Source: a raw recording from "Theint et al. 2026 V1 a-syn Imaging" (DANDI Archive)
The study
Lewy body dementias involve alpha-synuclein aggregates in cortical neurons and impaired visual perception. The authors inject primary visual cortex (V1) of Thy1-jRGECO1a mice with alpha-synuclein pre-formed fibrils, which seed such aggregates, or a control solution, then image the awake mice through a cranial window over the following months.

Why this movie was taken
It is one of many recordings of spontaneous or visually evoked activity, collected to compare treatments and times after injection. This head-fixed mouse faces a black screen, with no visual stimulus, 8 months after injection; the file does not say which injection it had. The field is in upper layers of V1. Left: jRGECO1a fluorescence, a red calcium indicator that brightens in neurons and their processes when they fire; aggregates are not reported. Right: same field, rise above each pixel's 30th percentile in this clip (dF/F), black 0% to white +60%, smoothed; its faint flickering grain is photon noise. Excerpt of 59.6 s, 150 frames about 0.4 s apart, each averaging 4 raw frames (10 Hz). Pixels 1.1 µm; each panel is about 410 µm wide. Frames were rigidly aligned; motion in depth remains and bleaching is uncorrected. The picture may be rotated or mirrored.

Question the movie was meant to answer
Which neurons or processes, if any, change in fluorescence without visual stimulation, when, and are changes isolated or shared across the field?

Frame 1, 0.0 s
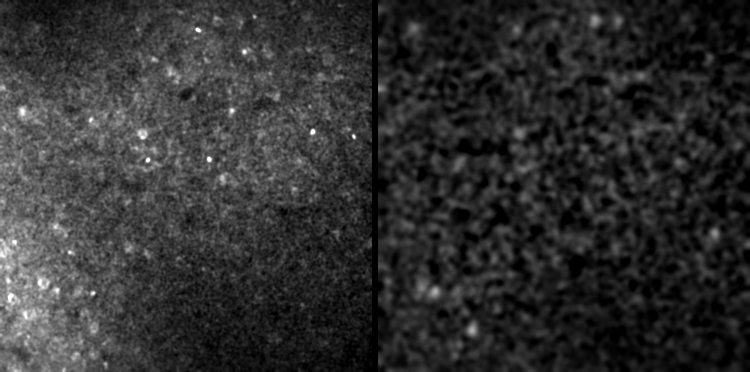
This is the upper-layer circuit of V1 in an awake mouse, where mainly excitatory pyramidal neurons carry jRGECO1a under the Thy1 promoter, amid a neuropil of dendrites and axons. When a neuron spikes, voltage-gated channels admit calcium, which binds the indicator. In V1 of such mice the signal halves within about 0.1–0.2 s of the last spikes (PMC6181368), so each transient reports very recent firing, and one that lasts a second probably needs continued spiking. Without a stimulus, this activity arises from recurrent cortical, thalamic and arousal-related input. In other work, alpha-synuclein aggregates disturb synapses and excitability; this recording can show only how active these cells are, and the injection is unknown.

A few somata appear as rings, because the indicator is exported from the nucleus; they are clearest in the bright lower-left cluster. The compact, very bright puncta are probably indicator held in lysosomes, as shown for jRGECO1a in mouse V1 (PMC4846379), or lipofuscin, and cannot be read as aggregates or as firing. The dark gap in the upper neuropil is probably a vessel.

The clip opens during a mild shared elevation, with the neuropil about 7% above its resting level in every quarter of the field. Modest rises also sit on a few spots, including two at the lower-left ring-shaped cell and one some 55 µm away at the cluster's lower edge. These may be the tails or onsets of transients, but one frame cannot separate them from noise.

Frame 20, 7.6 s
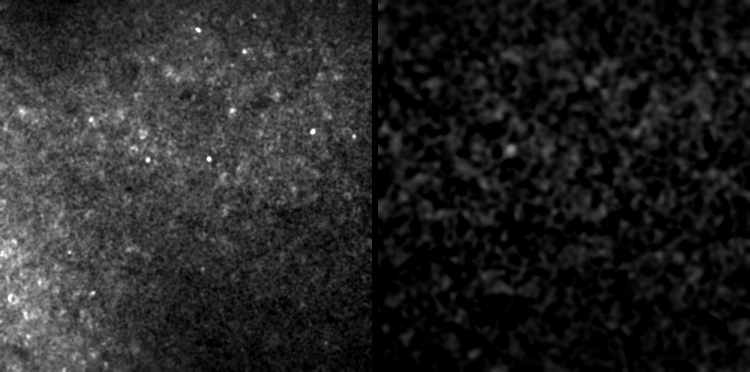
Single neurons fire briefly here, both within shared lifts and outside them. At 0.4 s the neuropil is about 12% up and two cells are bright, one near the left border and one at the cluster's lower edge. By 0.8 s two others have replaced them, a lower-left cluster-edge neuron and one near the upper border, and the latter is still strong at 1.2 s as the neuropil falls. Near 2.4 s, the ring-shaped cell in the upper-left neuropil brightens alone among its immediate neighbours, probably after a short burst, and is back near baseline by 4.0 s, one of the quiet points of this stretch.

Around 6.4 s at least four separated spots rise together: one about 30 µm up and left of that cell, two in or beside the lower-left cluster, including the edge neuron of 0.8 s, and one on the right. The neuropil lifts about 7%, so a common recurrent or arousal-related input may have recruited a sparse subset. At 6.8 s the neuropil has nearly settled, yet the neuron up and left of the ring-shaped cell is at its brightest. Its later peak shows firing of its own beyond the shared event.

By 7.6 s these have faded, leaving a weak signal in a neighbour just below the ring-shaped cell, strongest at 7.2 s.

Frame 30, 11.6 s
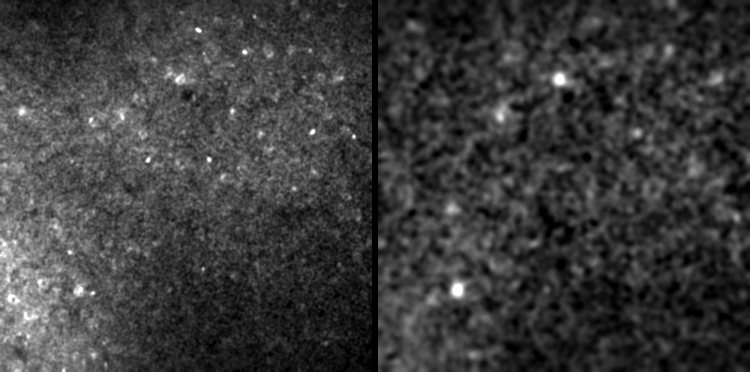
The network falls quiet and is then recruited twice, each time through a different sparse set of neurons. By 8.8 s activity is near its floor across the field. At 9.6 s the upper-left ring-shaped neuron begins to rise, and at 10.0 s a neuron about 55 µm to its left brightens strongly. By 10.4 s the ring-shaped neuron is joined by a close pair on the right and by a cell below it, while the neuropil lifts about 11%. The somatic signals are nearly all gone by 10.8 s, with the neuropil at about half its peak. A second, larger lift at 11.6 s brings strong signals in a soma beside the dark upper gap and in the lower-left cluster-edge neuron seen at 0.8 and 6.4 s, plus a weaker one up and left of the ring-shaped cell, at the same place as the neuron of 6.4–6.8 s.

Shared input with changing participants fits this. A fall within 0.4 s is compatible with the fast decay reported for jRGECO1a in these mice, and the puncta, which do not report calcium, keep their brightness. The lifts therefore probably include real synaptic or axonal calcium, although a small depth shift cannot be excluded.

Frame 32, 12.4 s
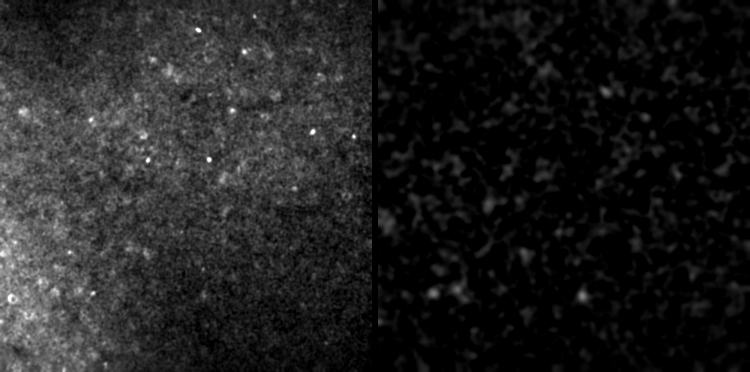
The second recruitment ends unevenly across cells, and then the whole field falls back to its floor. By 12.0 s the soma beside the dark gap has lost nearly half of its signal and the cell up and left of the ring-shaped neuron is near background. The neuron at the edge of the lower-left cluster stays strong, and a neighbour about 25 µm away brightens beside it. That staggered pair fits firing in individual cells, perhaps through shared local input, better than a uniform change in light.

At 12.4 s both are reduced to weak remnants, another soma in the darker area to the right shows a weak rise, and the neuropil drops everywhere from about 8% above rest to just below it. This takes 0.4 s, some two to four half-decay times of jRGECO1a in V1 of these mice (PMC6181368), so an end of shared activity is fast enough to explain it. The puncta and the resting somata keep their appearance, which argues against a large change of depth. The lower-left soma is dim at rest, so its fading from the raw image follows from the loss of its calcium signal. The simplest reading is that input to the field and spiking in these cells stop together, though sparse firing below detection may continue.

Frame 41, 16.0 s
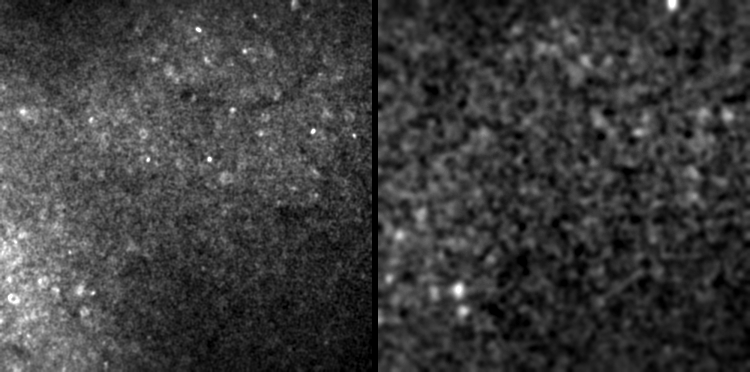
The clearest event is one neuron firing largely on its own, before a broader recruitment. The cell, one of a close pair of somata below the upper-left ring-shaped neuron, rises weakly by 13.6 s during an 8% field-wide lift, when a neighbour just below the ring-shaped neuron is clearer. It peaks among the sampled frames at 14.4 s, when that neighbour has faded, lingers at 14.8 s as the neuropil darkens, and is gone by 15.2 s. Signal lasting about a second, with an indicator that halves within 0.2 s, fits repeated spiking better than a single brief burst, and its independence from the neuropil argues against depth motion.

At 15.6 s the lower-left cluster-edge neuron active at 0.8, 6.4 and 11.6 s fires again. By 16.0 s a second soma about 25 µm away joins it, with weaker spots elsewhere in the cluster and on the right, and the neuropil is about 13% up. The edge neuron's return suggests recurring drive to it. At 16.0 s the image structure changes slightly and new soma outlines appear, so a small depth shift may add to this lift. The bright profile cut by the upper border could be firing or a cell moving into view.

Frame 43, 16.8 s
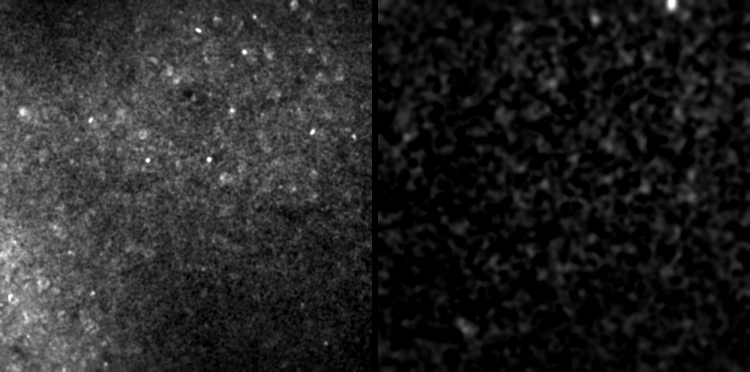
The recruitment ends within 0.8 s and the field returns to near its resting level, with one profile as the exception. Of the two neurons at the edge of the lower-left cluster, the stronger keeps a weak remnant at 16.4 s and is undetectable by 16.8 s; the second is already gone at 16.4 s. A weak signal appears lower in the cluster at 16.4 s, and a faint spot left at 16.8 s lies about 20 µm from the second neuron and overlies a soma, possibly a neighbour.

The neuropil is still about 11% up at 16.4 s and drops to 2% at 16.8 s, well after the two somata began to fade. That order fits continuing axonal or dendritic activity after the edge neurons stop. The step down is slow enough for calcium clearance, so it need not be motion, though a small depth shift seen at 16.0 and 16.4 s also relaxes here. The upper-left ring-shaped neuron is sharply outlined yet shows no clear rise, which fits a cell in focus and at rest.

The profile at the upper border stays strong throughout. Outlasting the neuropil lift would fit prolonged firing, but residual motion could also bring this cut-off cell into view.

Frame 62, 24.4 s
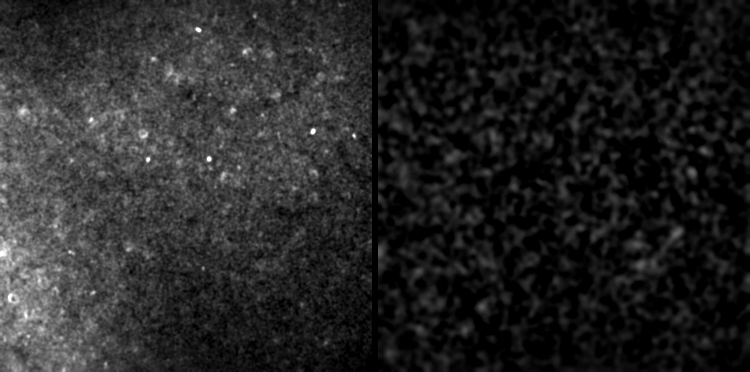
The strongest event here is a burst in the upper-left ring-shaped neuron, set among several sparse recruitments. At 18.0 s it rises weakly during a 7% neuropil lift, and two lower-left somata, well below the pair of 16.0 s, brighten too. At 18.4 s the ring-shaped neuron flares to the top of the dF/F scale and its whole soma fills with signal. It is as bright at 18.8 s, when the neuropil has fallen to about 2%, and only a trace remains at 19.2 s. Sustained spiking in this cell fits well, because the surrounding puncta do not change. A neuron about 75 µm below it rises with it, and again at 20.0 s.

At 20.8 s two neurons near the upper border brighten during another lift, with a weaker pair higher in the cluster. One upper neuron stays bright for about 2 s, through 22.0 s as the neuropil darkens and up to 22.8 s, so it must have fired repeatedly. The profile cut by the upper border, absent at 18.0 s, is strong from 21.2 to 22.0 s; firing and motion into view remain unresolved.

No clear somatic transient appears at 23.2 or 24.4 s. The puncta and resting somata look unchanged, so most of these cells probably are quiet.

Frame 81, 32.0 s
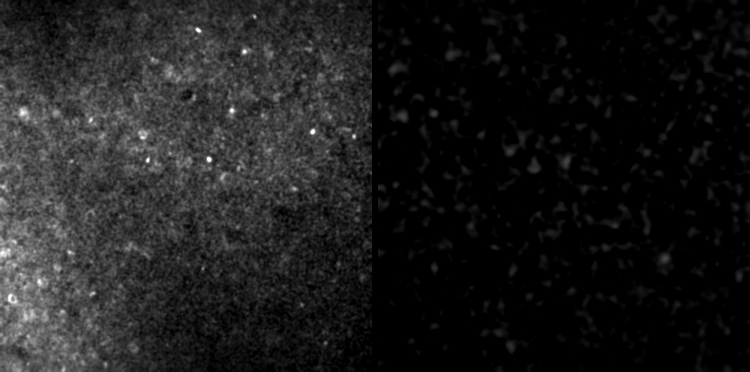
The circuit keeps recruiting small, changing sets of neurons, and some fire with no field-wide lift. At 25.2 s one of the close pair below the ring-shaped neuron, probably the cell of 14.4 s, brightens strongly. At 25.6 s, during a 7% neuropil lift, a neuron low in the lower-left cluster, also active at 20.0 s, and one near the upper right rise strongly; by 26.8 s both have faded and a neighbour about 20 µm from the upper-right cell is active instead. The upper-left ring-shaped neuron rises at 26.4 s, and at 27.2 s two neighbours 35–50 µm away fire with it. At 28.0 s two other cluster somata brighten, as does the profile at the upper border.

At 30.0 s the neuropil is at its floor, yet the ring-shaped neuron flares alone. It stays bright at 30.4 s as the cell of 25.2 s fires again, and at 30.8 s a right-sided soma dominates. One cluster soma is strongest at 31.6 s, when the neuropil has settled. Neighbours active at different times suggest selective synaptic drive more than one field-wide command.

At 29.6 and 32.0 s no somatic transient is clear. The puncta and somata look as they do during lifts, so these are probably real lulls, though weak firing could go undetected.

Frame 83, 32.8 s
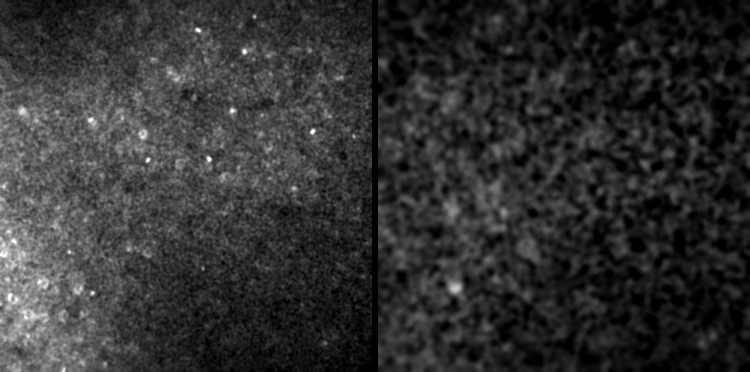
A new recruitment starts from the low at 32.0 s, and one neuron at the edge of the lower-left cluster stands out. The neuropil is about 1% up at 32.4 s with no clear somatic transient, then rises to about 7% by 32.8 s, more in the left half and most around the cluster. In that last step the neuron rises well above its surroundings; it lies where the cluster-edge cell fired at 11.6 and 16.0 s, so this is probably the same neuron again. Spiking within a shared rise in synaptic input would fit.

The bright puncta and the resting somata keep essentially the same appearance across these frames, so a change of depth is unlikely to explain the lift. Sharper outlines in some cluster somata may come from modest calcium rises there, or from a shift too small to detect. The unequal lift across the field also fits stronger input near the cluster better than a uniform change in light. A broad, weak patch near the close pair active at 14.4 s may be an out-of-focus cell. The upper-left ring-shaped neuron is visible yet shows no clear rise, so the recruitment again leaves out a cell that fired strongly minutes of the clip's scale earlier, at 30.0 s.

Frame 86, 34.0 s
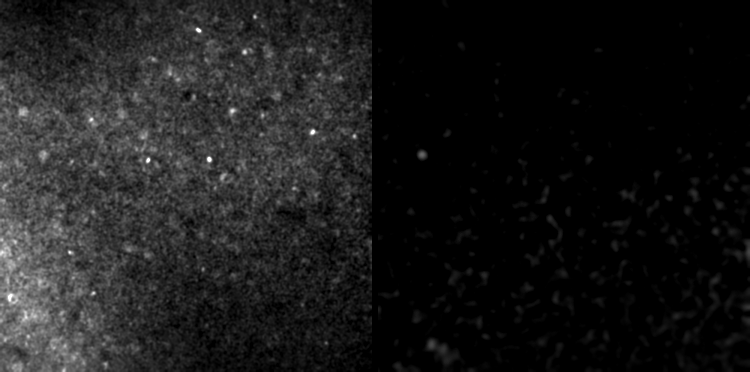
The recruitment peaks at 33.2 s as a second neuron joins, then ends within 0.8 s. That neuron, about 30 µm up and left of the ring-shaped cell and at the same place as the cell of 6.4–6.8 and 11.6 s, goes from no clear signal to very bright in one step, while the lower-left cluster-edge cell brightens further. Both keep weak signals at 33.6 s and have no clear one by 34.0 s. Such a fall fits calcium clearance after a brief burst, given the indicator's fast decay in these mice. The cluster-edge soma fades from the raw image because it is dim at rest.

The neuropil falls from about 9% above rest to zero at 33.6 s, then to about 7% below it at 34.0 s, further in the upper half than in the lower. The main puncta keep their brightness through both steps, so a withdrawal of shared synaptic and axonal activity is the better reading; depth motion would have to be very small. One isolated soma on the left stands out weakly at 34.0 s, in that frame alone. Against a dark, steady field this is probably a small local transient, but one frame is thin evidence.

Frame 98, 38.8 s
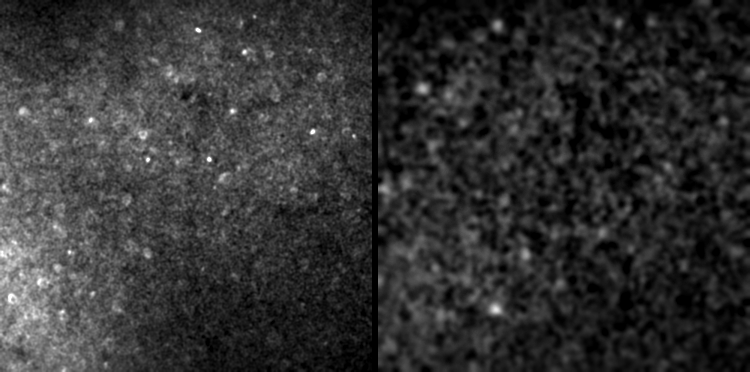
V1 goes through three more field-wide lifts, and only two of them include clear activity in individual neurons. At 34.8 s the recurring neuron at the edge of the lower-left cluster rises strongly and two near the upper right rise more weakly. By 35.2 s only a weak remnant is left in the cluster-edge cell, while another neuron near the upper border is up; by 35.6 s everything is at the floor, so each probably fired at most a brief burst.

At 36.4 s the neuropil lifts about 6% in all parts of the field with no clear somatic transient. The puncta and somata look as they do before and after, so axonal and dendritic activity driven by input from elsewhere, or by cells out of this plane, explains it better than depth motion. In other work, neuropil calcium in mouse V1 fluctuates coherently over long distances without any stimulus-driven cause (PMC5519560).

After lows at 37.2 and 38.0 s, a third lift at 38.8 s brings up a neuron on the inner side of the cluster and weaker ones in the upper left. The isolated soma of 34.0 s is gone by 34.8 s, as expected of a brief transient.

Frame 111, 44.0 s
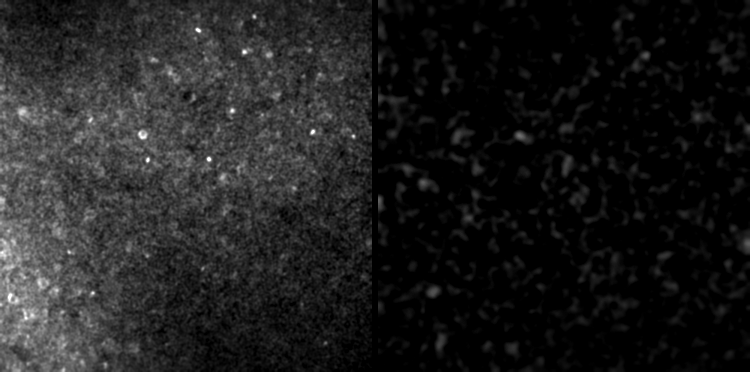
After one last shared lift, V1 neurons fire mostly one or two at a time. At 39.2 s, as the lift peaks at about 9%, a right-sided soma, at the position of the one that dominated at 30.8 s, flares and the cluster's inner neuron is still active. By 39.6 s the neuropil has dropped and only a weak remnant of the inner neuron is left. With a smaller lift at 40.4 s, a cell below the upper-left ring-shaped neuron brightens strongly, beside a stable punctum, and is nearly gone by 40.8 s. A soma between the ring-shaped neuron and the cluster, about 75 µm from the cell of 14.4 s and so a different neuron, is strong at 41.6 s.

At 42.4 s only a diffuse patch remains there; by 43.2 s a compact signal returns about 8 µm away, either the same cell firing again or a close neighbour. Neurons near the upper border rise too, one at 42.8 s and another at 43.2 s. All this happens while the neuropil stays within about 2% of rest and the puncta keep their appearance, so local drive fits better than shared input or motion.

At 44.0 s the field is near its floor. The ring-shaped neuron shows a weak rise, probably modest firing.

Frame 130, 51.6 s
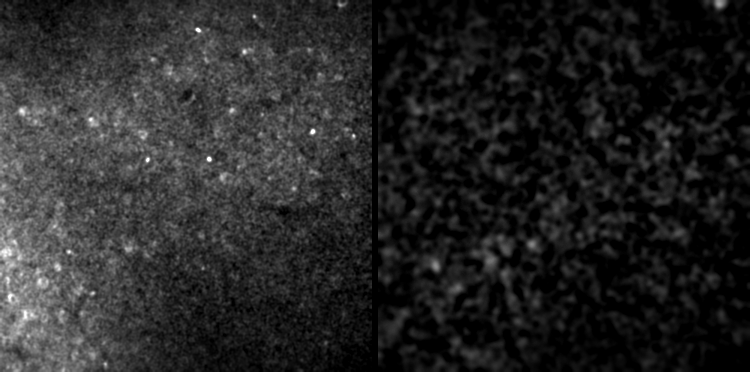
The upper-left ring-shaped neuron fires strongly on its own account, and then three shared lifts follow with small, partly repeating sets of neurons. At 44.8 s the neuropil is at its floor, yet the ring-shaped neuron flares to the top of the scale. A neuron about 75 µm below it, which also rose with it at 18.8 s, and one in the lower-left cluster brighten too. Common input to a few selected cells fits this well.

At 45.2 s a neuron deep in the cluster rises weakly; at 46.4 s, in the first lift, the same soma is stronger. At 46.8 s the recurring cluster-edge neuron fires strongly. By 48.0 s the field is almost black and one soma on the right shows a soft patch, weak and confined to that frame. The deep cluster cell is up again at 48.4 s over dark neuropil. At 48.8–49.2 s the cluster-edge neuron fires once more, joined by a cell in the darker area to its right and then by the upper neuron of 20.8 s. All are gone by 50.4 s.

The third lift, at 51.2–51.6 s, is milder, with weak cluster signals and a profile at the upper border about 50 µm from the earlier one, hence another cell. The ring-shaped neuron is faint at 46.4 and 49.2 s, so a small shift in depth or a low resting signal is possible, but puncta beside it stay unchanged.

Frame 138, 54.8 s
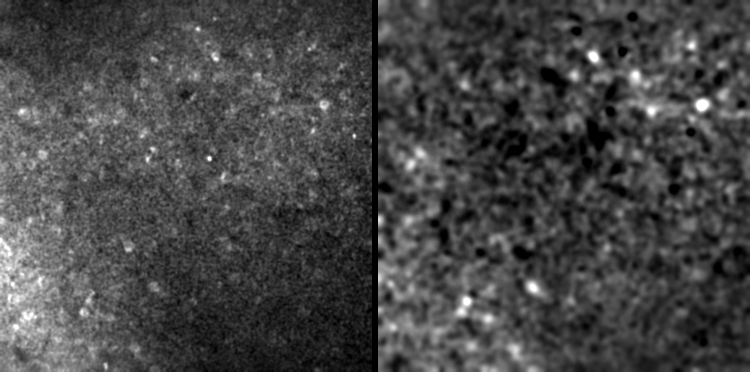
V1 falls quiet, one neuron then fires strongly, and the tissue moves. At 52.0 s the recurring lower-left cluster-edge neuron rises weakly over darkening neuropil, fitting a small local burst; by 53.6 s no clear somatic transient remains.

At 54.4 s a soma deep in the cluster, the one active at 46.4 and 48.4 s, flares far above its neighbours as the neuropil lifts about 7% across the field. Most bright puncta and neighbouring somata keep their appearance, so this is among the best evidence here for a real burst, and the lift probably includes real synaptic or axonal calcium. Arousal-related input could drive both.

By 54.8 s that flare is gone. Calcium clearance could reduce it to a small remnant in 0.4 s, but movement out of the plane may have helped. Many other cells brighten at once, including a newly outlined ring-shaped soma at upper right, and the neuropil reaches about 16% above rest, its highest. Several puncta dim and one almost vanishes, and the fine structure of the whole image changes far more than at any earlier lift. A real depth shift, possibly from a body movement, swapped cells into view, so this is not evidence of mass recruitment, though some cells may also be firing.

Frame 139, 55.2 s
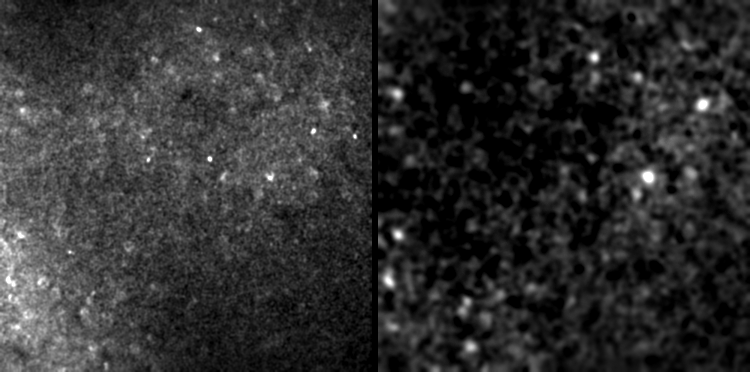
The shared rise at 54.8 s shrinks within 0.4 s from about 16% to 6% above rest, leaving a few separate cells bright; much of this reflects tissue moving in depth again, with calcium clearance probably adding to it. Several upper and right-sided puncta that had dimmed are bright again, whereas one upper punctum stays nearly lost and the fine structure of the field still differs from before, so the plane has returned only partway. The neuropil is near its resting level in the upper left but keeps a lift of 6–8% elsewhere, from either uneven displacement or lingering local activity.

The upper-right ring-shaped soma stays strongly elevated although its outline softens, which makes some real firing in it more likely. The lower-left pair weakens, and the cell to its right nearly vanishes. A compact profile at mid-right appears abruptly, very bright, as do two cells on the outer side of the cluster. These may have fired, but none was distinct at 54.8 s, so movement into view explains them equally well.

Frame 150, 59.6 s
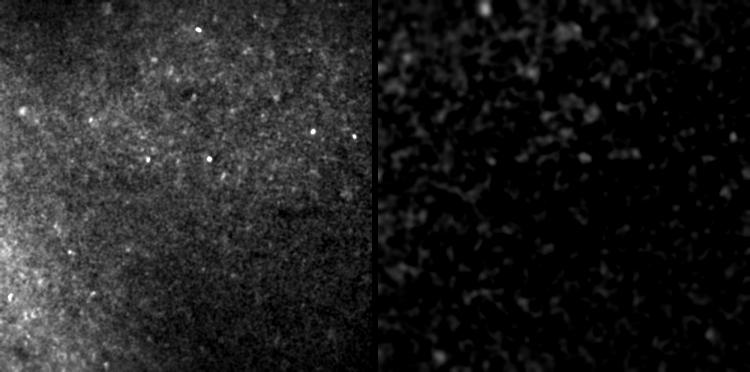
V1 winds down from the 54.8 s disturbance to sparse activity. The mid-right profile stays very bright at 56.0 s, when the upper-right ring-shaped neuron has lost its signal, fades at 56.4 s and is gone by 56.8 s. Its persistence as the neuropil darkens strengthens the case for sustained firing. Yet newly outlined somata at 56.0 s, one right of the dark gap and one below centre, suggest that the plane was still shifting.

At 56.4 s a ring-shaped soma at the lower edge of the cluster flares to the top of the scale, over neuropil at its resting level, and stays elevated through 58.4 s. The peak followed by a two-second tail fits a strong burst with repeated firing, although the soma also came into clearer view. The neuropil lifts everywhere at 58.0 s and peaks at 58.4 s, when a few separated somata brighten, one of them below centre, then recedes toward the upper left. That uneven retreat could be lingering axonal or synaptic calcium, or tilt of the tissue.

By 59.6 s only faint signals remain, plus a profile at the upper border in the left half of the field, far from the one of 16.0 s and so another cell. One upper punctum has not recovered, so the plane ends slightly displaced. The clip ends with changes both isolated and shared, the shared part after 54.8 s confounded by depth motion.

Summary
Mainly excitatory neurons in upper V1 report spiking through calcium binding to jRGECO1a. Without a visual stimulus, V1 stayed mostly quiet, interrupted by brief, sparse recruitments of somata. These were commoner during shared neuropil lifts of roughly 6–13% (among them 0.4, 10.4, 11.6, 16.0, 20.0–21.2, 33.2, 38.8–39.2, 48.8 and 54.4 s) than during lows. Some neurons recurred: a lower-left cluster-edge cell rose about ten times, and the upper-left ring-shaped neuron flared at 18.4–18.8, 30.0–30.4 and 44.8 s. Recurrent and arousal-related inputs are plausible drivers, but neither was measured. Before 54.8 s the puncta and the fine structure of the tissue stayed nearly constant through lifts and collapses, and the indicator halves within 0.2 s in these mice (PMC6181368), so most collapses fit the end of shared activity. At 54.8 s the tissue did move in depth, and it returned only partway. By 59.6 s, only weak signals remained.

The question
Largely answered for somata, partly for neuropil. A small, changing subset of somata brightens without stimulation, mostly one to four clearly at a time. Isolated changes are best supported where somata rise or stay bright over neuropil near rest: the ring-shaped neuron at 2.4, 18.8, 30.0 and 44.8 s (the last with a few partners), its neighbour at 6.8 s, and others at 14.8, 22.0, 31.6 and 43.2 s. Changes shared by separated cells and neuropil appear at 6.4, 10.4, 11.6, 33.2 and 54.4 s. Much of the neuropil change is probably neural, because it is coherent across the field while puncta do not follow it, but small depth shifts and out-of-focus signal cannot be excluded without a reference. The lows do not prove silence. From 54.8 s, cells moving into view confound the count. Neither injection nor aggregate effects can be inferred.

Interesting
1. The ring-shaped neuron and a neuron about 75 µm below it brightened together repeatedly (18.8, 20.0, 30.4 and 44.8 s), at 44.8 s with the neuropil at its floor. Their traces correlate at about 0.65, above the strongest pairing expected by chance. Common input or a synaptic link could explain this. Moderate confidence in the pairing, low in its cause. Test with longer recordings, then paired recording or stimulation of one cell.

2. Neighbouring neurons at the lower-left cluster edge were active at different times (12.0, 16.0, 28.0 s), and a pair near the upper right, about 20 µm apart, alternated at 25.6–26.8 s. Selective local input could explain this. Moderate confidence. Test with fast volumetric imaging, a calcium-insensitive reference fluorophore, and tracking of running and pupil size.

3. Compact puncta persist through lifts and lows and change clearly only when the tissue moves at 54.8 s, so they probably hold lysosomal indicator, known for jRGECO1a in V1 (PMC4846379), or lipofuscin. Moderate confidence that they do not report spiking; low confidence in their identity. Test with spectral imaging, then LAMP1 and phospho-synuclein staining of the same tissue.

